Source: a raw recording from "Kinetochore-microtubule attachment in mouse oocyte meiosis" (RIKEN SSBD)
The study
The authors ask how the stability of kinetochore-microtubule attachments is regulated in space and time during meiosis I in mouse oocytes, including the roles of Aurora B and C kinases, phosphatase and Cdk1.

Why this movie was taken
It is one of a set of oocytes expressing an H2B-tagged (chromatin-targeted) FRET sensor of Aurora B/C activity, apparently filmed to follow the sensor with the Aurora inhibitor AZD1152. The archive says 500 nM was added 1.5 h after nuclear envelope breakdown, but the frame of addition and the stage at the first frame are not recorded, and this oocyte may be an untreated control. Left: confocal fluorescence, maximum projection of 5 planes 5 µm apart; green is the donor channel, magenta the acceptor, scaled separately, so hue is not a calibrated activity ratio. Right: transmitted light, middle plane. 47 frames, about 5.03 min apart, 0 to 231.3 min; field 30 µm, 0.119 µm per pixel. Smoothed, fixed contrast, bleaching uncorrected; whole-field jumps are probably microscope re-centring.

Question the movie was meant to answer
How does the Aurora B/C sensor signal on the chromosomes behave over time, and does it change if the inhibitor is added?

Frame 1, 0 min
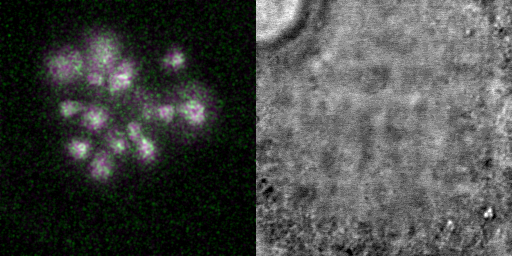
This is a mouse oocyte in meiosis I, when 20 bivalents (paired homologues joined by crossovers) must attach to a spindle built without centrosomes. Microtubules capture kinetochores, often wrongly at first. In other work, Aurora B/C phosphorylates outer kinetochore proteins and loosens these attachments so they can be corrected, phosphatases oppose it, and rising Cdk1 activity helps attachments stabilise later. The H2B tag places the sensor along the chromatin, so it reports the kinase-phosphatase balance there rather than at kinetochores specifically. In the original Aurora sensor design, phosphorylation lowers FRET, so AZD1152 would be expected to raise acceptor emission relative to donor.

The chromosomes are already condensed but not aligned: roughly a dozen separate or clustered masses, some probably holding several bivalents, scatter across about 20 µm with no plate. Granular cytoplasm surrounds a smoother central region, and no nuclear envelope is discernible. Together these suggest early prometaphase, shortly after nuclear envelope breakdown, though the stage is inferred. Softer masses are probably out of focus in the sparse projection.

Donor and acceptor both mark the chromatin, so the sensor is loaded; their fine mottling is mostly noise, and this frame alone cannot say how active Aurora is or whether inhibitor is present.

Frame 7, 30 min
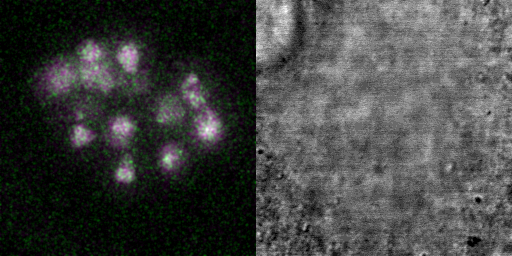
The bivalents are still in prometaphase and are spreading apart rather than gathering into a plate. For the first 20 min they move slowly: two neighbouring masses that touched at the start draw apart, and lower masses shift outward by a few micrometres. By 30 min the chromatin forms a loose, open arrangement around a sparser centre. In other work on mouse oocytes, microtubules assemble into a ball among the chromosomes, which move along its surface into a ring before they biorient. That probably explains this spreading, although microtubules are unlabelled here.

Not all of the rearrangement is chromosome movement. At 25 min the sampled depth evidently changes, because masses sharpen or blur together and the transmitted-light contrast reverses, so the drop to about ten visible masses does not show that bivalents merged.

Donor and acceptor remain together on the chromatin, but their balance is not quite fixed. The acceptor rises by about 3 to 4% relative to the donor over 30 min, close to the frame-to-frame scatter. If it continues, it would point to falling phosphorylation of the sensor; by itself it is too small to show a change in Aurora B/C activity.

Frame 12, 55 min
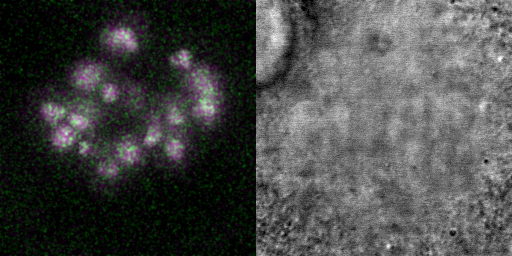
The bivalents are probably forming a prometaphase belt, strengthening the earlier reading of outward movement around a microtubule ball. Between 30 and 45 min clusters on one side loosen into smaller masses, while one bivalent-sized mass still sits near the middle. By 50 to 55 min that mass lies farther out, nearer the lower group, and the uppermost mass has moved about 2 µm outward. About fifteen masses now surround a nearly empty centre in a ring roughly 20 µm across.

Chromosomes covering a whole sphere would fill the middle of a projection, so the gap suggests a belt viewed near its axis, although a faint central mass remains and sparse planes could miss others. In other work, chromosomes travel along the surface of the round spindle to the rim of its future equator (PMC12457643). Attachments themselves are not visible here, and some of the added masses may simply have come into focus.

The acceptor is now about 4 to 6% higher relative to the donor than at the start. The shift is small but has lasted since about 40 min, so sensor phosphorylation may be declining slowly while the chromosomes reorganise.

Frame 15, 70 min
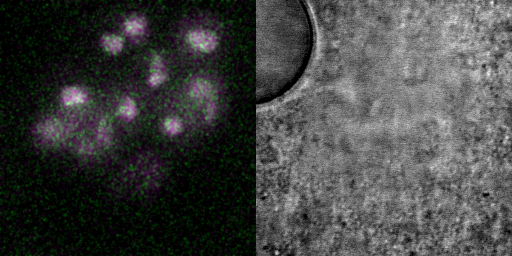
The bivalents are moving individually, and some now occupy the middle of the group. One mass from the lower rim appears to travel about 5 µm inward in 15 min. The upper pair, touching at 60 min, separates to roughly 3 µm, and two neighbours near the middle part in opposite directions. Such divergent movement cannot be whole-field drift. Microtubule motors or growing spindle fibres probably drive it, with kinetochores still gaining and changing attachments; neither is labelled. No plate has formed.

This weakens the belt reading at 55 min: the emptier centre was short-lived. Bivalents may be crossing the spindle surface, or the arrangement may be tilting.

Sampled depth alternates between frames, so the softened lower groups and fewer distinct masses at 70 min do not show chromatin loss or merging. The inward track is therefore probable rather than certain.

The acceptor now stands about 6 to 10% above its starting balance with the donor, in both bright and dim chromatin. A gradual, chromosome-wide rise of this kind is what falling Aurora B/C phosphorylation of the sensor would give. Donor signal has dimmed while acceptor has held, so donor bleaching must also be considered.

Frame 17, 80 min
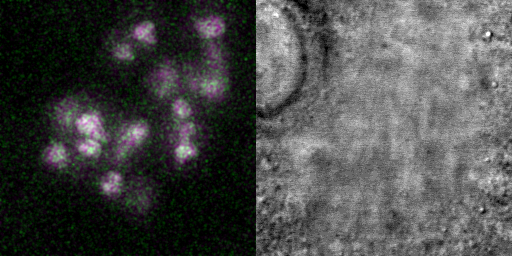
The bivalents are still moving in different directions and have not congressed to a plate. After a partly shared displacement by 75 min, the central mass moves nearly 2 µm toward the lower group while the two uppermost and the upper outer masses hold or move away from it. By 80 min this leaves a gap between upper and lower groups. Microtubules are probably pulling bivalents in different directions as a spindle takes shape, but neither spindle nor poles can be identified.

The central mass also changes from a short oval to an oblique body about 5 µm long. This could be a bivalent stretched by opposing forces on its homologues, one rotating into view, or two overlapping.

The lower masses have sharpened again and about fifteen are distinguishable, supporting the earlier view that their fading reflected sampled depth. For the same reason, the column resolving from one broad mass is not evidence of bivalents separating.

The Aurora B/C sensor's acceptor-to-donor balance holds at about 9% above the start, even though focus has changed. The shift is therefore not an effect of one focal depth, and reduced sensor phosphorylation remains a good explanation.

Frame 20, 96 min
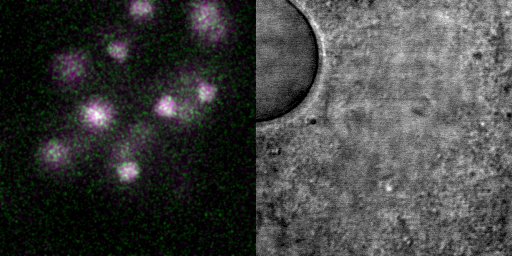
The bivalents are still in prometaphase and dispersing along different paths, not congressing. The upper pair separates steadily from about 3 to 5.5 µm. A mass in the left-hand group travels about 5 µm toward that pair while its lower neighbour barely moves, and a lower mass on the opposite side drifts 3 to 4 µm away until 91 min. Such selective movement points to local forces, probably microtubule motors or growing fibres carrying individual bivalents over the forming spindle; lasting attachments cannot be inferred.

The oblique central body resolves into two rounded masses by 85 min, nearly 3 µm apart by 91. This favours overlapping bivalents over the single stretched bivalent considered at 80 min.

By 96 min only about nine masses remain visible, but the cytoplasmic droplet abruptly sharpens and changes contrast, so a focus shift probably took the others out of the sampled planes. The Aurora B/C sensor keeps its raised acceptor-to-donor balance, 8 to 10% above the start, without rising further. Individual masses differ by about as much as that, so the change shows only in the average over all chromatin.

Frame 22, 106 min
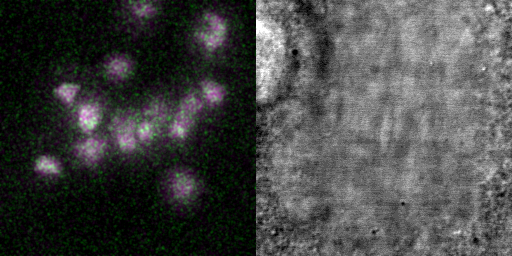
The bivalents may be starting to gather into a loose band, the first hint of congression, but this is not yet a plate. At 101 min about fourteen masses are visible again, confirming that the earlier loss was a focus effect. Several lie end to end in an oblique row, which may have been forming out of view.

By 106 min the row's lower end has moved nearly 2 µm upward, while a triangular bivalent and an upper neighbour have moved roughly 2.5 and 1.5 µm down toward it. The lone lower mass barely moves, so this is not just field drift. Opposing movements toward a common zone fit a spindle becoming bipolar, though at least four masses remain outside it. A tilting arrangement could also flatten the row.

Transmitted light shows granule-poor cytoplasm with faint streaks across the row; these could be spindle fibres or stretched bivalents.

Donor and acceptor are both dimmer than in the sharpest masses at 96 min, but their balance is unchanged and remains about 8% more acceptor-rich than at the start. The Aurora B/C sensor has therefore settled at a new level rather than responding to the row forming.

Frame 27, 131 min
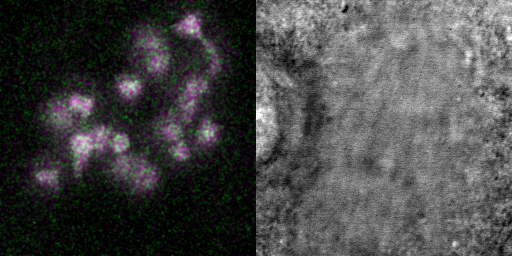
The bivalents have not formed a plate but remain in prometaphase, and some now look stretched, probably under pulling forces. The row at 106 min bends by 111 min and then breaks up, leaving masses around a sparse centre by 131 min. That early hint of congression was therefore either transient or a matter of viewing angle.

From 121 to 126 min, a short tail on the upper outer bivalent becomes a thin, curved thread about 5 µm long, and at 131 min it reaches toward the column of chromatin below. A left-hand mass also keeps a pointed tail from 116 min onward. Mouse centromeres lie near chromosome ends, so kinetochores pulled by microtubules could draw chromatin into such points. The thread may be one stretched bivalent, but an edge-on or neighbouring bivalent is possible, and neither kinetochores nor correct attachment can be seen.

The acceptor stays about 8 to 12% above its starting balance with the donor, the highest level so far. Donor signal has begun to recover while this balance holds, which progressive donor bleaching would not produce. Lower sensor phosphorylation is now the likelier cause. The thread is too faint to judge local Aurora B/C activity.

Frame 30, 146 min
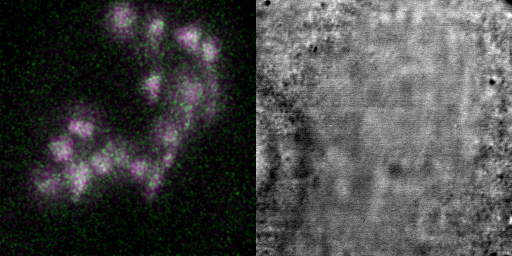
The bivalents remain unaligned in prometaphase and spread away from the centre, so a plate is no closer. From 131 to 146 min two upper masses move roughly 4 µm outward while the tailed bivalent and its neighbours travel 3 to 4 µm the opposite way; the outermost lower-left mass moves only about 1 µm, so field drift cannot explain this. The masses form an incomplete ring about 20 µm across, again suggesting bivalents carried along the surface of a microtubule mass, probably by motors, without stable alignment.

The thread still extends from the upper outer bivalent at 136 min, but by 141 a gap separates that bivalent from an arch of chromatin below. This weakens the idea of one persistently stretched bivalent: the thread may have belonged to a neighbour, recoiled or left the sampled planes.

At 146 min a focus change blurs the arch, so the new central mass may simply have become visible. The Aurora B/C sensor keeps its raised acceptor balance, about 9 to 10% above the start. Dispersal is therefore widest while the sensor reads low phosphorylation, though that coincidence does not show cause.

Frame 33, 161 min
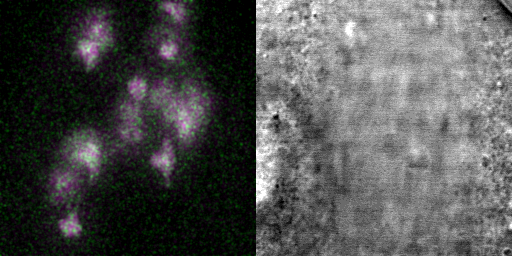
The bivalents remain in prometaphase, still changing neighbours with no plate, so the incomplete ring at 146 min was also transient. It first shifts largely as a unit, then its arch of chromatin breaks up by 156 min into a diffuse upper mass and a compact lower bivalent with a pointed tip. From 156 to 161 min most sharp masses move about 2 to 3.5 µm in a similar direction, probably partly drift, but this tailed bivalent barely moves, so its position relative to the others changes. Its persistent tip could be chromatin drawn out by microtubules at a kinetochore, although its attachment is unseen.

A lone mass appears beyond the lower-left group by 156 min; it may have travelled about 4 µm or entered the sampled planes. Chromatin now spans about 25 µm and reaches the field edge, so the count is incomplete.

Donor and acceptor dim together in softer masses, and their overall balance stays about 10% more acceptor-rich than at the start. That lasting rise is what reduced Aurora B/C phosphorylation predicts. Delayed alignment alone would not indicate inhibition, since untreated mouse oocytes also take hours to align chromosomes.

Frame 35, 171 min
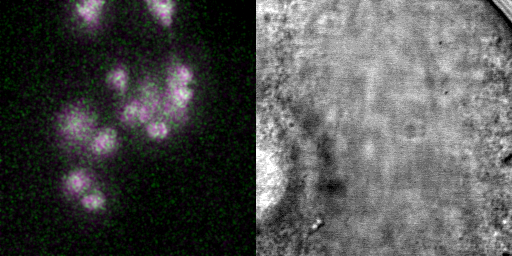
The bivalents remain in prometaphase, drawing together in some places and separating in others, with no shared plate. Most chromatin moves the same way by about 3 to 5 µm between 166 and 171 min, and the cytoplasm and oocyte edge shift with it, so this is largely whole-field displacement.

Local movement remains beneath it. The two lowest masses close steadily from about 5 to under 3 µm, while two left-hand neighbours, unresolved at 161 min, part from roughly 2.5 to 3.5 µm. In the last 5 min the tailed bivalent and its upper central neighbour approach by about 2.5 µm, as the upper outliers fall farther behind. Bivalents are probably still sliding along spindle microtubules, though rotation of the arrangement could shorten some distances.

The tailed bivalent becomes a compact, two-lobed body without an obvious tip. Its stretch either relaxed or turned out of view, weakening the 161-min reading of sustained pulling.

Donor and acceptor stay balanced on sharp masses, so Aurora B/C activity shows no evident change.

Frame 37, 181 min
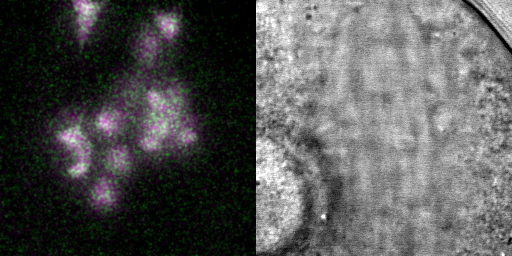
The bivalents remain in prometaphase, with local movements but no common plate. One upper outlier, seen beside its neighbour at 176 min, moves about 4 µm toward the main group by 181, closing the gap by roughly 3 µm, while its neighbour follows more slowly. The other upper mass shows a pointed tail directed the same way. Microtubules are probably pulling these stragglers inward, although a simultaneous shift of the oocyte edge means focus or tilt may contribute. In transmitted light the granule-poor zone now carries long faint streaks running toward the nearby oocyte edge, probably spindle fibres.

On the left, two masses become joined by a curved chromatin bridge by 176 min; their centres then draw from about 6 to 4 µm apart and the bridge brightens. This could be one bent, stretched bivalent shortening, or neighbouring bivalents overlapping. The two lowest masses part to about 4 µm, so their approach at 171 min was not lasting.

The larger cluster blurs, so apparent merging is unreliable. Donor-acceptor differences vary between masses, while the Aurora B/C sensor's overall balance stays about 8% more acceptor-rich than at the start.

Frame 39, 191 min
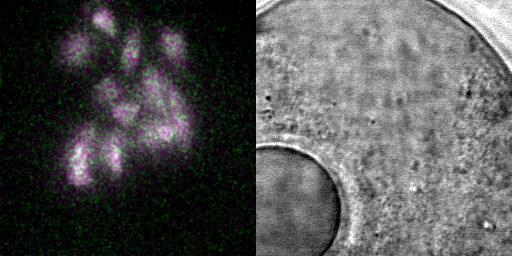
The bivalents remain in prometaphase, with chromatin closing in from both ends but no single plate forming. By 186 min the upper mass with the pointed tail is replaced by two bodies about 3.5 µm apart, so that tail may have been an overlapping neighbour rather than chromatin stretched by pulling. By 191 min several masses occupy the formerly sparse zone between upper and lower groups, while the large cluster resolves and then forms a curved band.

The hooked left-hand chromatin becomes a straighter rod about 6 µm long by 191 min. The rod, its neighbour and one upper mass now lie roughly parallel. Opposing microtubule pulls on homologues could orient bivalents this way, which would be an early sign of a common spindle axis, but rotation or overlap could look the same.

The oocyte edge and droplet sharpen and reverse contrast by 191 min, so a focus change limits tracking and may explain some arrivals. The Aurora B/C sensor's donor and acceptor show no clear shift beyond mass-to-mass variation.

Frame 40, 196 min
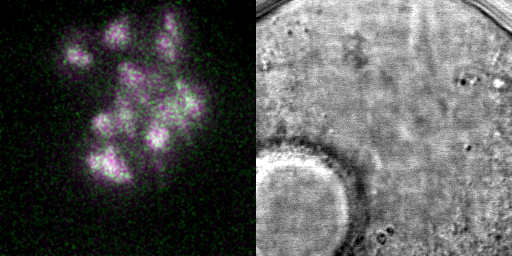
The bivalents remain in prometaphase, and the parallel orientation at 191 min does not persist, so it gives no lasting sign of a common spindle axis. A single wedge-shaped mass about 5 µm wide replaces the two lower rods. They may have converged and overlapped, or one may have left the sampled planes.

One upper mass lies about 2 µm farther inward while its left-hand neighbour moves less than 1 µm, and the curved band gives way to a diffuse cluster beside a compact bivalent. Microtubules are probably still moving bivalents separately. However, the droplet reverses contrast and the oocyte edge shifts, so a focus change makes the five-minute tracks uncertain.

The upper right mass becomes a two-lobed body about 6 µm long, with faint transmitted-light streaks nearby. A bivalent under tension or two overlapping bivalents could explain this.

The right cluster is donor-rich, about 15% below the average acceptor-to-donor balance of the other masses, but the lower and upper masses are not. This is local and may reflect depth or noise. Averaged over all chromatin, the Aurora B/C sensor is still about 6% more acceptor-rich than at the start.

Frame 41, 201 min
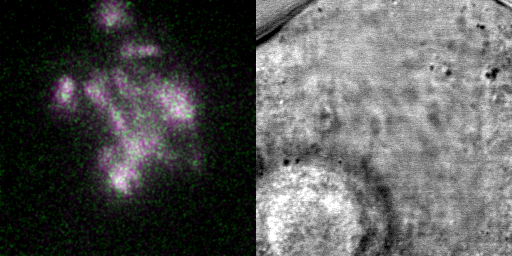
The bivalents remain in prometaphase, with no shared axis or plate. The wedge, the two-lobed upper body and the compact central bivalent no longer stand out. Chromatin instead forms an oblique rod about 6 µm long, a second rod of roughly 4 µm at a steep angle to it, a broad right cluster and a compact lower mass topped by diffuse chromatin. The rods may be bivalents stretched by microtubules or overlapping neighbours. If stretched, their differing orientations would mean opposing pulls are not yet coordinated along one bipolar spindle.

The oocyte edge and droplet shift by 2 to 3 µm and the droplet's contrast changes, so a field displacement and focus jump prevent secure tracking. The lower mass and an upper one shift broadly the same way; the new mass at the upper field edge may simply have entered view.

The right cluster no longer looks donor-rich, so that tilt at 196 min was not sustained. The Aurora B/C sensor still shows no general shift.

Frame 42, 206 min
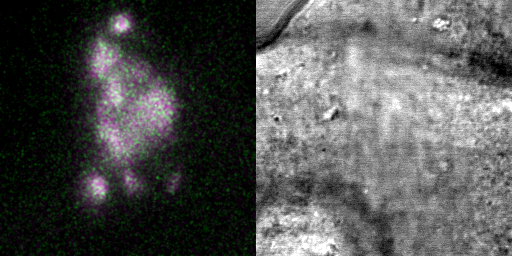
The oocyte's surface begins to change shape as its chromatin draws together. At 201 min the nearby edge was a smooth arc; by 206 min it bends sharply inward at one side, and a dark band continues from that notch across the oocyte, leaving a cap of granular cytoplasm beyond it. This may be the start of a cleavage furrow below a forming polar body, although a fold brought into focus could look similar after one frame. If it is a furrow, the oocyte is leaving meiosis I with its chromosomes unaligned.

Most chromatin now lies in a compact group, with several masses end to end in a column about 11 µm long beside a broad right-hand cluster. The column runs toward the new cap rather than across its base, and one small mass projects beyond the dark band; three others lie at the opposite end. That is not the arrangement of a metaphase plate in a spindle pointing at the cortex. Faint streaks in the granule-poor cytoplasm partly overlie the column and could be spindle fibres or chromatin.

The field and focus also shift, so individual masses cannot be followed from 201 min, leaving the stretching proposed for the two rods unsupported. The Aurora B/C sensor is now only about 4% more acceptor-rich than at the start, less than at 131 to 171 min. Denser overlap could contribute.

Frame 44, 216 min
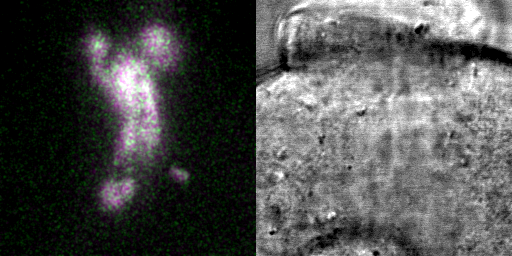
The oocyte is pushing out a polar body-like protrusion while its chromatin stays in one piece. By 211 min a cap with notches on both sides stands out from the surface, and by 216 it is a dome about 23 µm wide with a dark furrow along its base. Its growth over 10 min on the side toward which the chromatin points favours a first polar body over a fold, so the oocyte has probably entered anaphase or is attempting cytokinesis.

The main chromatin group narrows from about 10 to 5 µm while staying roughly 12 µm long. At 211 min it appears as two parallel columns about 3.5 µm apart, and by 216 these close into one bright band. The columns lie side by side along the axis toward the dome, so they are not two sets of homologues moving to opposite poles. The band also runs along that axis instead of across it, and transmitted-light streaks run the same way. This argues against a metaphase plate: bivalents are probably strung along the spindle.

Upper masses project onto or past the furrow, while two lower masses, closing from about 4 to under 2 µm, and a small lone mass remain deep in the oocyte. Chromatin therefore straddles the division site, although the projection cannot place it exactly in depth. The Aurora B/C sensor stays about 6% more acceptor-rich than at the start, though the brightest chromatin begins to saturate.

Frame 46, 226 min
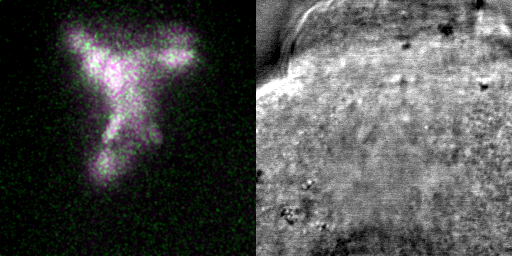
The protrusion persists, but the oocyte does not divide its chromatin into two sets. The dome's base stays about 22 to 23 µm wide at 221 min, and the chromatin remains one connected body reaching from the furrow into the oocyte. Homologues may still be linked, or their spindle attachments may not pull them to opposite poles; neither is visible.

The lower stragglers catch up: the small lone mass closes by nearly 4 µm on the band's bright upper part and the larger lower mass by about 3 µm, until both lie against its lower end. Their approach toward the dome fits microtubules drawing late chromosomes together, or a spindle shortening.

The upper end splays. The two upper masses part steadily from about 7 to 12 µm along the base of the dome, while chromatin increasingly links them to the group, giving a Y. The arms lie close to the furrow line, so the chromatin may be spreading against the base of the protrusion as the furrow blocks its way. Unsorted or multiple spindle poles could also produce a Y, and some links may be overlap.

The Aurora B/C sensor's acceptor-to-donor balance varies between about 4 and 8% above the start, with no clear difference along the arms.

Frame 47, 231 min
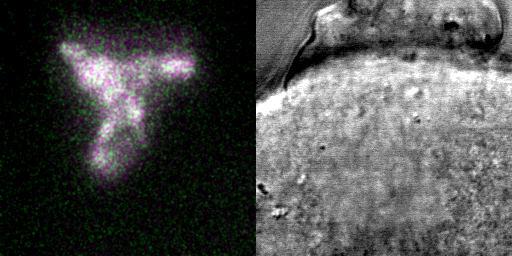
The oocyte ends the movie with a polar body-like protrusion still attached and its chromatin undivided. The dome remains about 23 µm wide above the dark furrow, while one Y-shaped mass lies mostly on the oocyte side. Both upper arms move about 1 µm inward from 226 to 231 min, and chromatin that projected past the furrow at 211 to 216 now lies along or below it. No homologue set has moved into the dome. In other mouse oocytes, loss of Aurora B/C function lets polar body extrusion begin but cytokinesis fails and the polar body retracts, as also reported with AZD1152 (PMC3937256). This oocyte may be heading that way, but retraction is not seen.

The small right-hand mass joins a strand that, with the opposite limb, encloses a chromatin-poor gap. A spindle with unsorted poles could shape it so, but neither microtubules nor poles are labelled.

Over 231 min, the sensor's acceptor rose about 10% relative to the donor in the first 70 min, held there until about 170, then eased to roughly 6%. That early rise is the direction expected for reduced Aurora B/C phosphorylation. With the unaligned chromosomes and undivided chromatin, it makes an inhibitor-treated oocyte more likely than an untreated one, though treatment is not recorded.

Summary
Mouse oocytes align 20 bivalents on a spindle built without centrosomes. Known work shows that Aurora B/C loosens faulty kinetochore-microtubule attachments and phosphatases oppose it. This oocyte's bivalents began condensed but scattered at 0 min. They spread into an open ring by 55 min, which may reflect transport around a microtubule mass, then moved in different directions and dispersed most widely at about 146 min. Rows or rings at 106 and 146 min did not last, and no metaphase plate ever formed. Chromatin drew together gradually, clearly by 191 min, and from 206 to 216 min tightened into a column. In the same minutes the oocyte surface notched and pushed out a polar body-like dome about 23 µm wide. The column pointed into this dome instead of lying across its base, and its end reached the furrow. From 221 to 231 min the chromatin splayed along the furrow into a Y but stayed one connected mass, with no homologue set delivered to the dome. The oocyte therefore probably tried to divide without separating its chromosomes. Microtubules and kinetochores were unlabelled, and focus shifts made many tracks uncertain.

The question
The sensor signal does change, by an amount too small to see safely in single frames. Averaged over chromatin, acceptor relative to donor rises about 4% by 30 min and 10% by 70 min, holds until about 170 min, then eases to about 6% by the end. The rise occurs in both bright and dim chromatin. Less phosphorylation gives a higher acceptor-to-donor ratio in this sensor design (PMC4798973), so this is the direction expected with AZD1152. Two sister oocytes (L7, L4) keep a nearly flat ratio and show no protrusion, whereas another (L17) rises about 10%, fails to form a plate and also protrudes at the surface with its chromatin undivided. Lasting bleaching is unlikely, because donor signal later recovers. This oocyte therefore looks inhibitor-treated, but no frame shows the addition and the grouping is an inference. The late decline may reflect dense, partly saturated chromatin or real rephosphorylation. The ratio comes from contrast-scaled projections, so its size is only relative, and the chromatin-wide tag cannot isolate kinetochores. Raw ratios and the treatment record are needed.

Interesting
1. The attempted division at 206 to 231 min, with chromatin straddling the furrow, fits other work in which oocytes lacking Aurora B/C function begin polar body extrusion, then fail cytokinesis and retract it (PMC3937256). The dome and undivided chromatin are fairly secure; failure is not, since filming stops first. Longer imaging with membrane and microtubule markers would decide it.

2. The oocyte may have entered anaphase despite unaligned chromosomes because its spindle checkpoint was weak. In other work, high doses of another Aurora inhibitor let oocytes bypass this checkpoint (PMC3937256). Confidence is low to moderate. A cyclin B or securin reporter, with kinetochore checkpoint proteins, would test it.

3. The chromosomes approached the cortex before dividing: the visible oocyte edge was about 18 µm from their centre at 161 min and 13 µm at 201, and by 216 the furrow was about 6 µm away. This could be spindle migration, which is actin-dependent in other mouse oocyte work, though the edge is only partly in view. Full-depth imaging with and without actin disruption would test it.

